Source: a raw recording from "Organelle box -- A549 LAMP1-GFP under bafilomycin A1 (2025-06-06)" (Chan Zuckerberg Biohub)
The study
Live, uninfected A549 human lung adenocarcinoma cells with GFP tagged onto their own LAMP1 gene were given bafilomycin A1 (5 or 50 nM), which blocks lysosomal acidification, or the vehicle DMSO, either about 3 h or about 20 h before imaging. Nine fields were filmed per condition.

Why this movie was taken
It is one field of the 5 nM, 3 h condition (well 05), one recording in a collection comparing dose and treatment time; it was not chosen for what it shows. Top left: LAMP1-GFP (lysosome marker). Top right: brightfield, one plane. Bottom left: nuclear stain. Bottom right: merge, GFP green, nuclei magenta. Spinning-disk confocal, 0.349 µm per pixel. Only 4 frames, at 3, 4.65, 5.65 and 6.65 h after treatment; the drug went in before the first frame, so there is no pre-treatment view. GFP is a maximum projection that may not span the full cell depth. Display contrast is fixed (gamma 0.7) and the brightest parts can saturate. Bleaching, drift and focus are uncorrected, and cells can move, divide or detach unseen between frames.

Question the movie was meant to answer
Do the brightness, size, number or position of LAMP1-GFP structures, or the cells and nuclei, change between 3 and 6.65 h after 5 nM bafilomycin A1, and how does this compare with DMSO?

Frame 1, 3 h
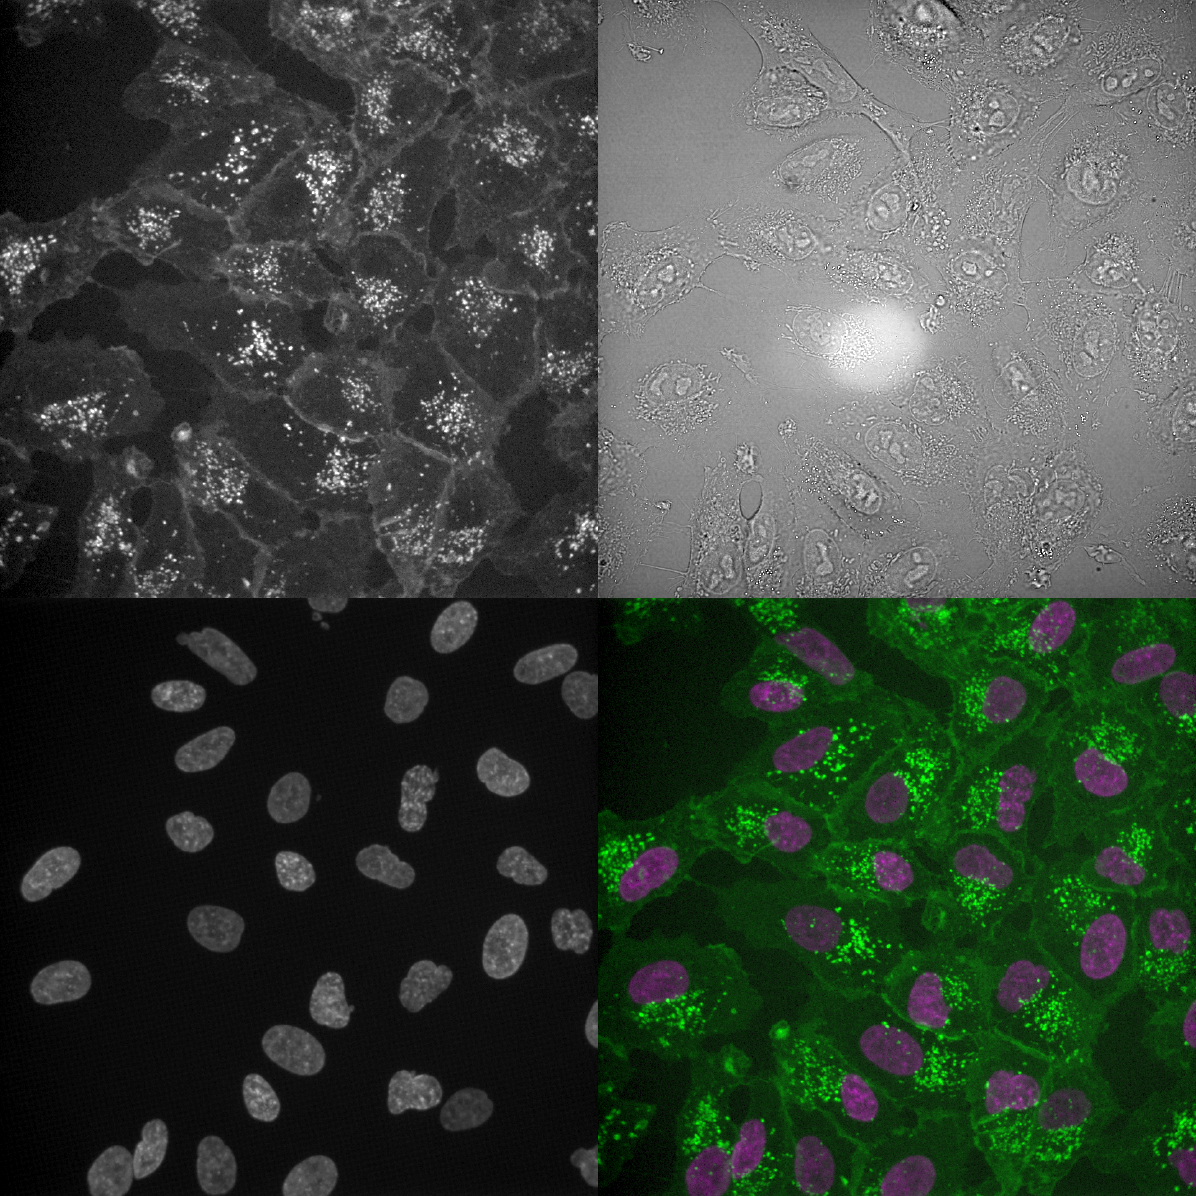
These A549 cells carry GFP on their own LAMP1, a heavily glycosylated protein of the membrane around lysosomes and late endosomes. In such cells the V-ATPase normally pumps protons into these compartments, so that acid hydrolases can digest material arriving by endocytosis and autophagy, while microtubule motors set where lysosomes sit. Bafilomycin A1 blocks the pump. The experiment asks whether lysosomes that cannot acidify then swell, multiply, cluster or disperse. LAMP1-GFP marks the membrane and does not measure pH, so the block itself is not visible.

Three hours into 5 nM drug, the cells look intact: they are spread and attached in a patchy monolayer, with clear nucleoli. Their lysosomes are numerous, mostly small separate puncta gathered to one side of each nucleus, probably around the microtubule-organizing centre, with fewer toward the periphery; large vacuoles are not evident. Fainter LAMP1 outlines cell borders, suggesting a surface pool: in HeLa cells much newly made LAMP1 passes through the plasma membrane on its way to lysosomes (PMC13193097), and lysosome exocytosis could add to it. Nuclei are in interphase, with no clear mitosis. Several are lobed or blebbed and a few have small DNA bodies nearby, possibly micronuclei, which are common in cancer lines. Two DMSO fields at the same time have LAMP1 puncta of similar brightness, apparent width and perinuclear placement, so no obvious lysosomal difference has appeared by 3 h, although the state before treatment is unknown.

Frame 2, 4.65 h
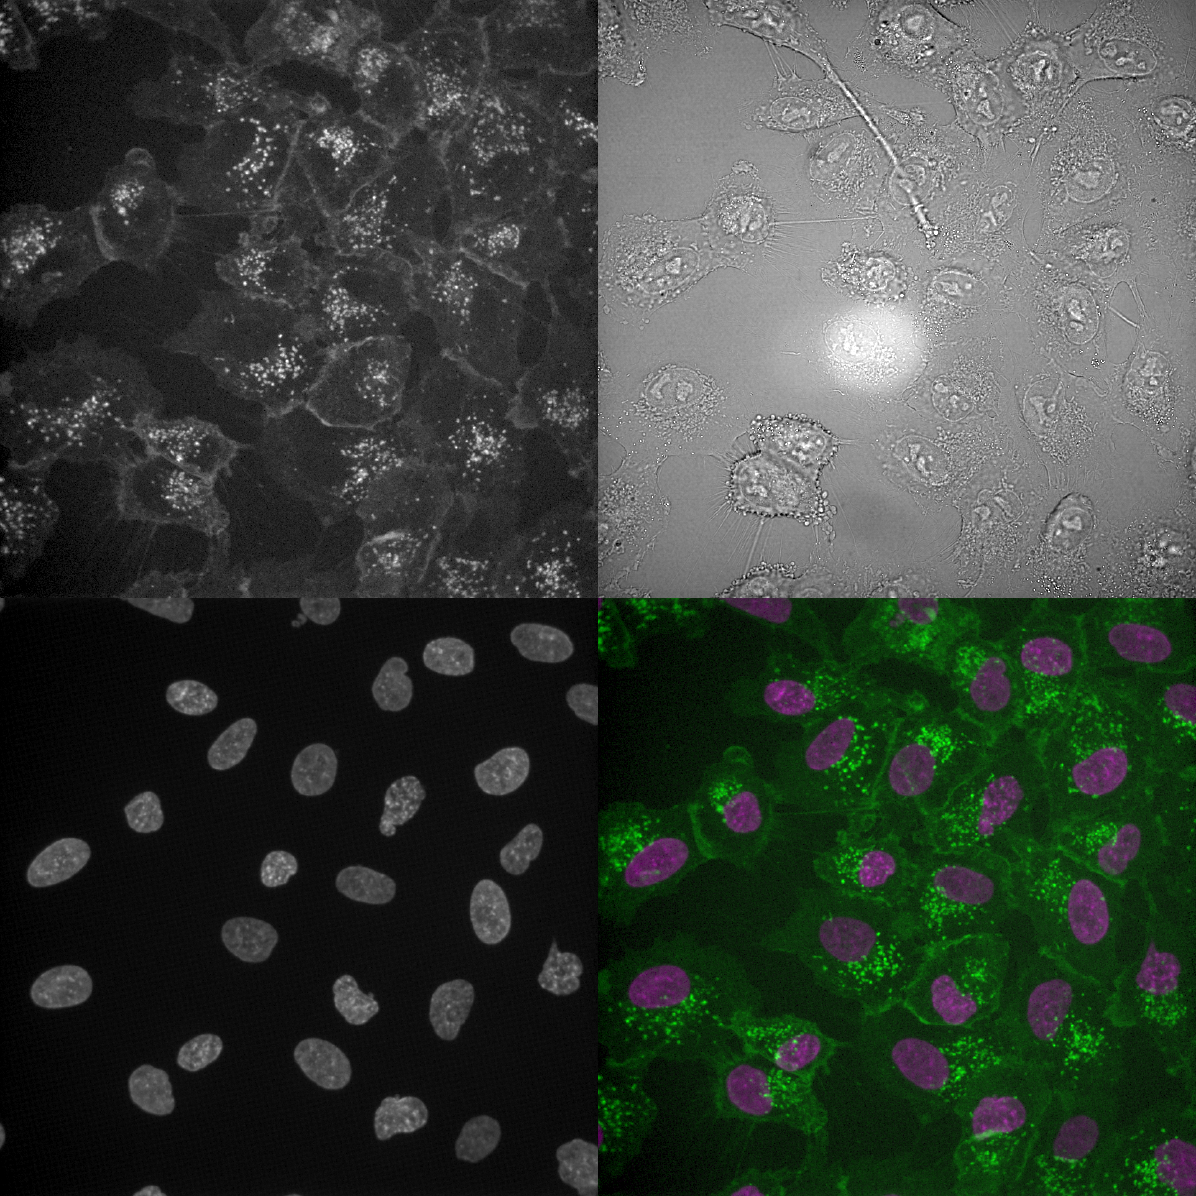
The cells spent this interval migrating and reshaping, while their lysosomes kept much the same organisation. Nuclei moved about 8 µm (median), roughly 5 µm per hour and about twice the rate in two DMSO fields, though one well each cannot tie that to the drug. An elongated cell at the top edge has advanced outward, its nucleus moving with it, and trails a long, unretracted tail of roughly 80 µm, probably because its rear adhesions release slowly. One cell at left, which carries a LAMP1-outlined bleb, and a pair at lower left are now compact and bordered by retraction fibres. LAMP1 faintly marks some of these fibres, supporting the surface pool proposed earlier.

Lysosomes remain small puncta beside the nuclei, some clusters tighter and others looser, without obvious swelling. LAMP1-GFP has dimmed by about a quarter, as it has in the DMSO fields over the same interval, so this loss is most simply bleaching rather than a bafilomycin effect on LAMP1. Several nuclei changed shape, one gaining a terminal bleb and another a pointed tip, probably as cytoskeletal forces deform a pliable lamina. No mitosis is evident, nor widespread death.

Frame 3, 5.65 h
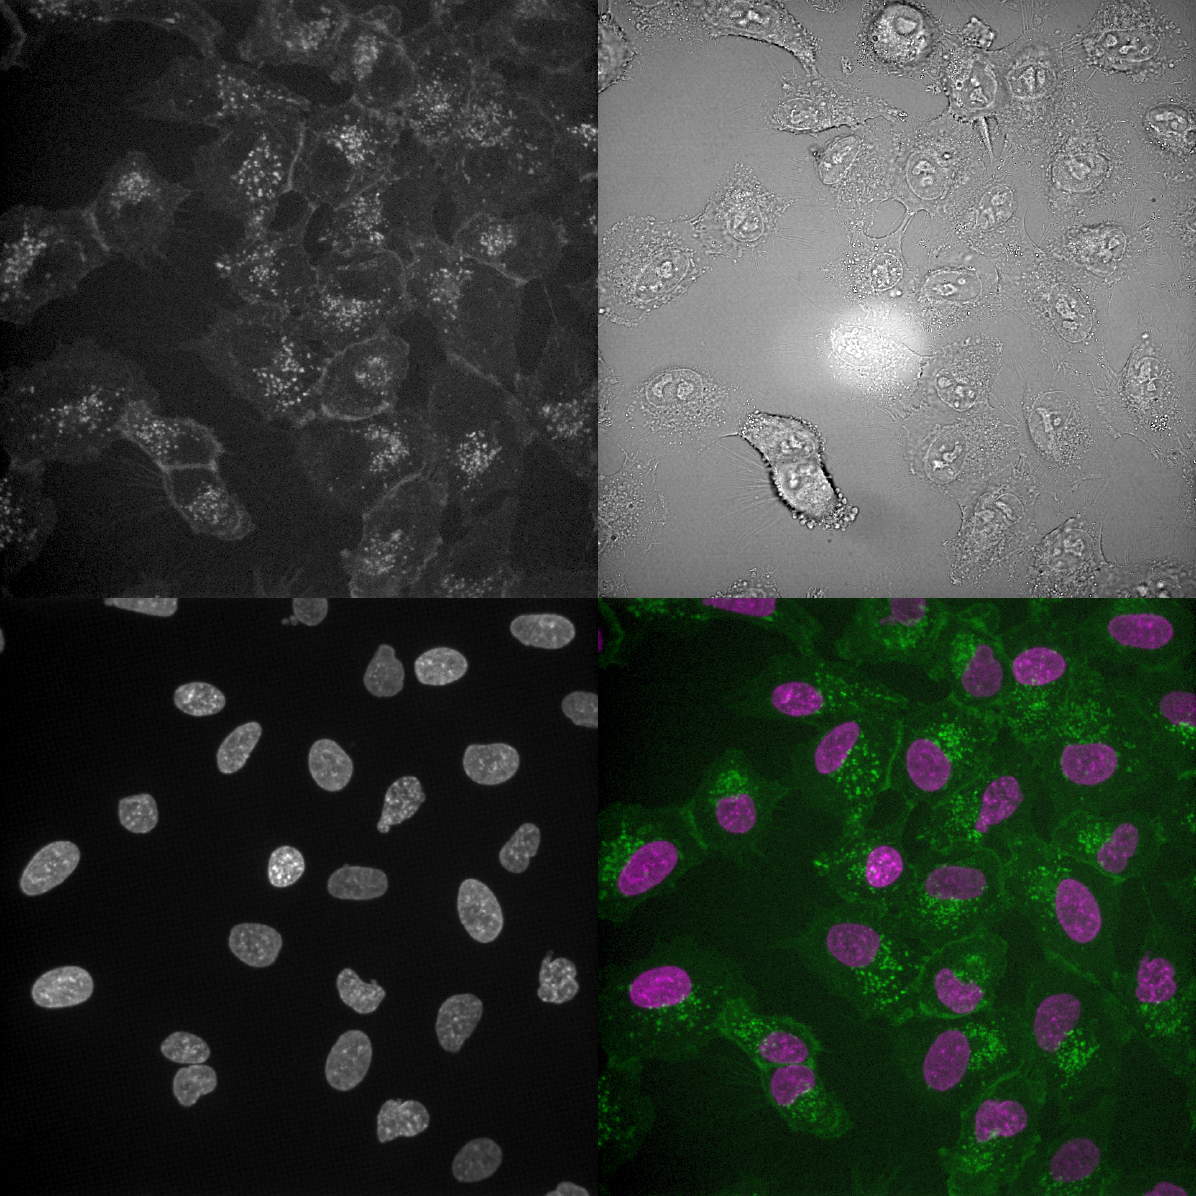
The cells have kept migrating, more slowly, at about 4 µm per hour, and some have now released their rear attachments. The elongated cell at the top edge has lost its long tail and keeps only a short one, which fits slow adhesion release followed by recoil, though the tail could also have broken off. The lower-left pair has pivoted to lie end to end, their nuclei almost touching across a clear LAMP1-marked border, with retraction fibres left behind. The cell at left has lost its LAMP1-outlined bleb and spread, so its compact form was reversible. At the top, meanwhile, one cell has begun to round up around an interphase nucleus and its neighbour has drawn in, leaving a spike-like tail. The pointed nuclear tip at right has shortened, supporting transient deformation by the cytoskeleton.

One central nucleus, already among the smallest, has rounded slightly and brightened about 1.7-fold without shrinking. Dye uptake explains this better than compaction, because nuclear stain is now rising in most cells, and still more in DMSO.

Lysosomes stay as small puncta beside the nuclei, without obvious swelling or dispersal. LAMP1-GFP has lost almost half its 3 h signal, and DMSO cells have lost the same proportion, so bleaching remains the simplest cause.

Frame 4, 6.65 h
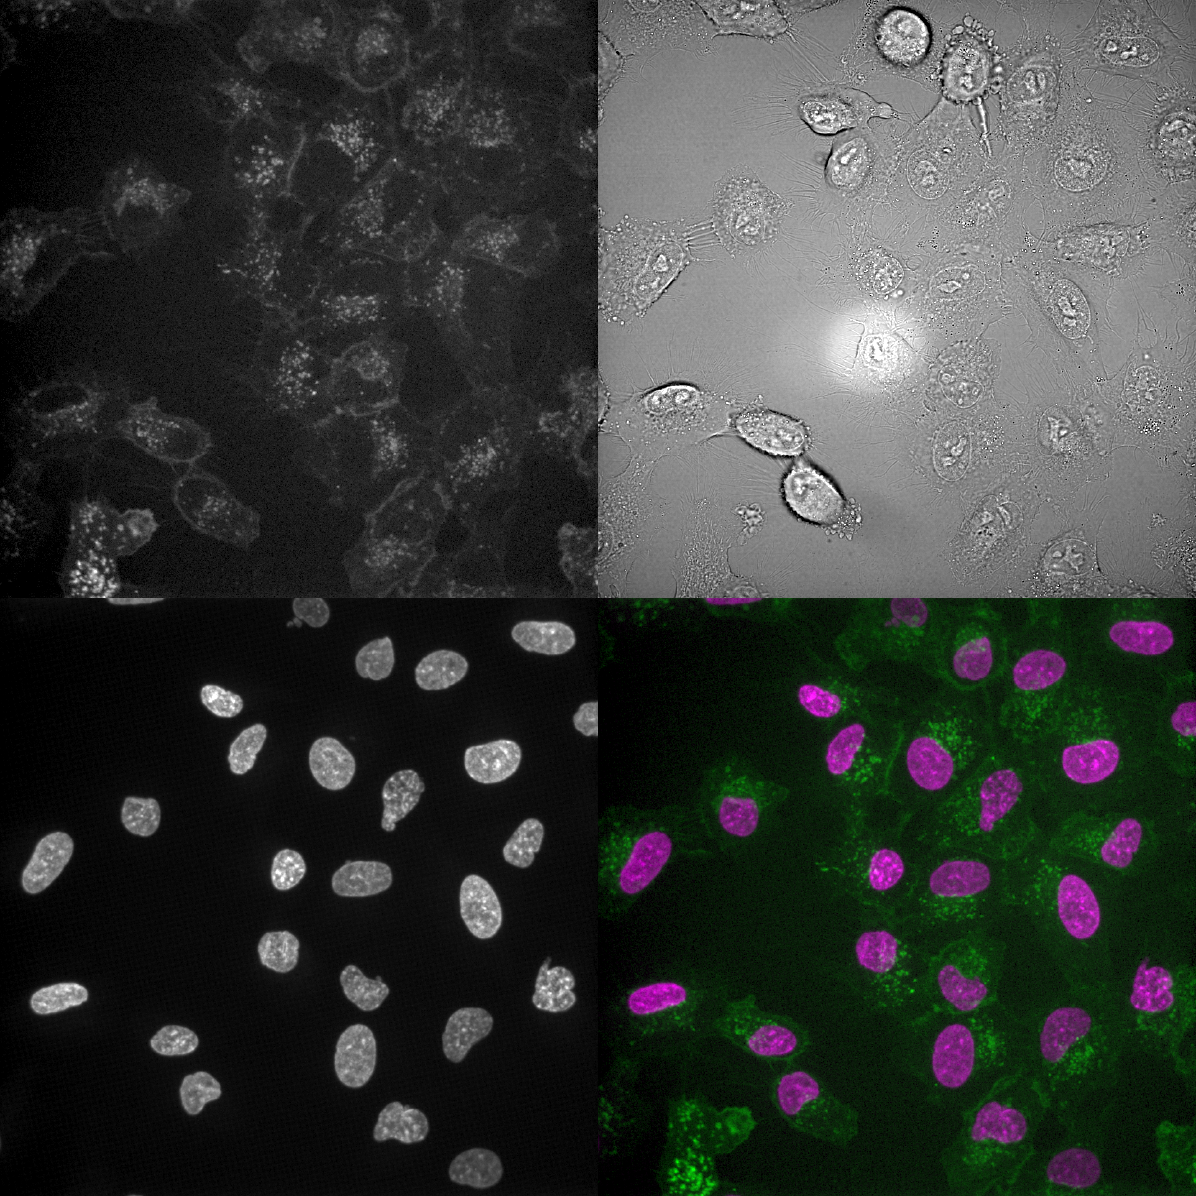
More cells have contracted this hour, while migration slowed to about 2 µm per hour. The two neighbours at upper left and the cell at lower left are newly compact and bright-edged, joining the two at the top, one now fully rounded and the other blebbing. Near the centre, another cell has drawn in around its nucleus, leaving branched retraction fibres. Three of these cells' nuclei lost about 26–34% of their projected area, as they would if squeezed or simply standing taller in a contracted cell. This probably reflects actomyosin tension exceeding adhesion, from ordinary migration or from stress. The rounded top cell keeps an interphase nucleus, so mitosis is not shown. The lower-left pair has pulled apart to a narrow contact.

In this hour about 11 of 78 nuclei followed in four bafilomycin fields shrank by over a fifth, against 1 of 34 in two DMSO fields. A drug contribution is therefore possible, but few wells were compared. The small central nucleus is still undivided, and its staining has risen no more overall than its neighbours', so neither mitosis nor unusual compaction is shown.

Most lysosomes remain small, perinuclear and dimmer. Their apparent width is about a tenth greater than at 3 h, which may mean slight swelling, tighter packing or blur. A cell newly entering at the lower-left edge has strikingly brighter LAMP1 puncta, about as bright as the puncta of this field at 3 h. That fits a cell from outside the illuminated area and supports bleaching; higher expression remains possible.

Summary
A549 lysosomes normally use the V-ATPase to acidify, while microtubule motors position them. Bafilomycin blocks that pump, but LAMP1-GFP reports lysosomal membrane, not pH, so the block was not seen directly. At 3 h the cells were spread, with many small LAMP1 puncta beside interphase nuclei and fainter LAMP1 at cell borders. By 4.65 h cells had migrated and reshaped; one trailed a long tail, and a compact pair stood on retraction fibres. By 5.65 h the tail had shortened and a compact cell at left had respread, so contraction could reverse, while a cell at the top began to round. By 6.65 h several cells were contracted, including one rounded and one blebbing cell at the top, and the lower-left pair was joined only by a narrow contact. Nuclear movement slowed from about 5 to 2 µm per hour. Through all this, lysosomes stayed mostly small and perinuclear, which suggests that their positioning largely persisted. LAMP1 signal dimmed in nearly every cell followed, while nuclear staining brightened; both also happened in DMSO. No mitosis or widespread death was evident.

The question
Partly answered, using two DMSO fields from one other well. LAMP1-GFP brightness fell by about 54% in this field and by 54–56% in DMSO, so bleaching explains it better than LAMP1 loss. Distinguishable puncta fell by about 40% in both, which follows from dimming and gives no evidence of fewer lysosomes. Position did not differ: puncta stayed perinuclear in both. No vacuoles formed, unlike mast-cell granules, which swell markedly within 6 h of 20 nM bafilomycin (PMC5584528). Mean apparent punctum width rose slightly here, from 1.8 to 1.95 µm, and by about 0.05 µm in DMSO. Contraction and nuclear narrowing at 6.65 h were commoner in most bafilomycin fields than in DMSO, but fields within a well are not independent. Effects already complete by 3 h, or too small to resolve, would be missed, so stability here does not mean the drug was inactive.

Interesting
1. Cell contraction and nuclear narrowing occurred together. The cell at left had a broad nucleus through 5.65 h and one a third smaller in projected area at 6.65 h; an upper-left neighbour and a central cell did likewise. In that hour about 11 of 78 nuclei in four bafilomycin fields shrank by over a fifth, but none in the sparsest field, against 1 of 34 in DMSO. Tension or rounding is plausible, caused by the drug, light or the well itself. The coincidence is clear, the cause is not. Test with myosin inhibition, replicate wells and cells imaged only once.

2. LAMP1 puncta widened slightly. The rise was about 9–11% here and at 50 nM, 7% and 2% in two other 5 nM fields, and 2–4% in DMSO. Dimming and noise alone do not reproduce it, but the change is smaller than one pixel, and packing, cell thickness or blur could cause it. Slight swelling is only a possibility. Test by super-resolution or electron microscopy. The bright cell entering at 6.65 h has puncta as bright as those at 3 h, supporting bleaching elsewhere.

3. Nuclear stain roughly doubled, most obviously after 4.65 h. DMSO nuclei rose earlier and further, to about 2.6–2.8 times, so the rise does not need bafilomycin and gives no support to dye being freed from neutralized lysosomes. Continued dye uptake is likely, possibly slower in drug-treated cells or simply timed differently between wells. Test with a histone reporter and matched staining times.

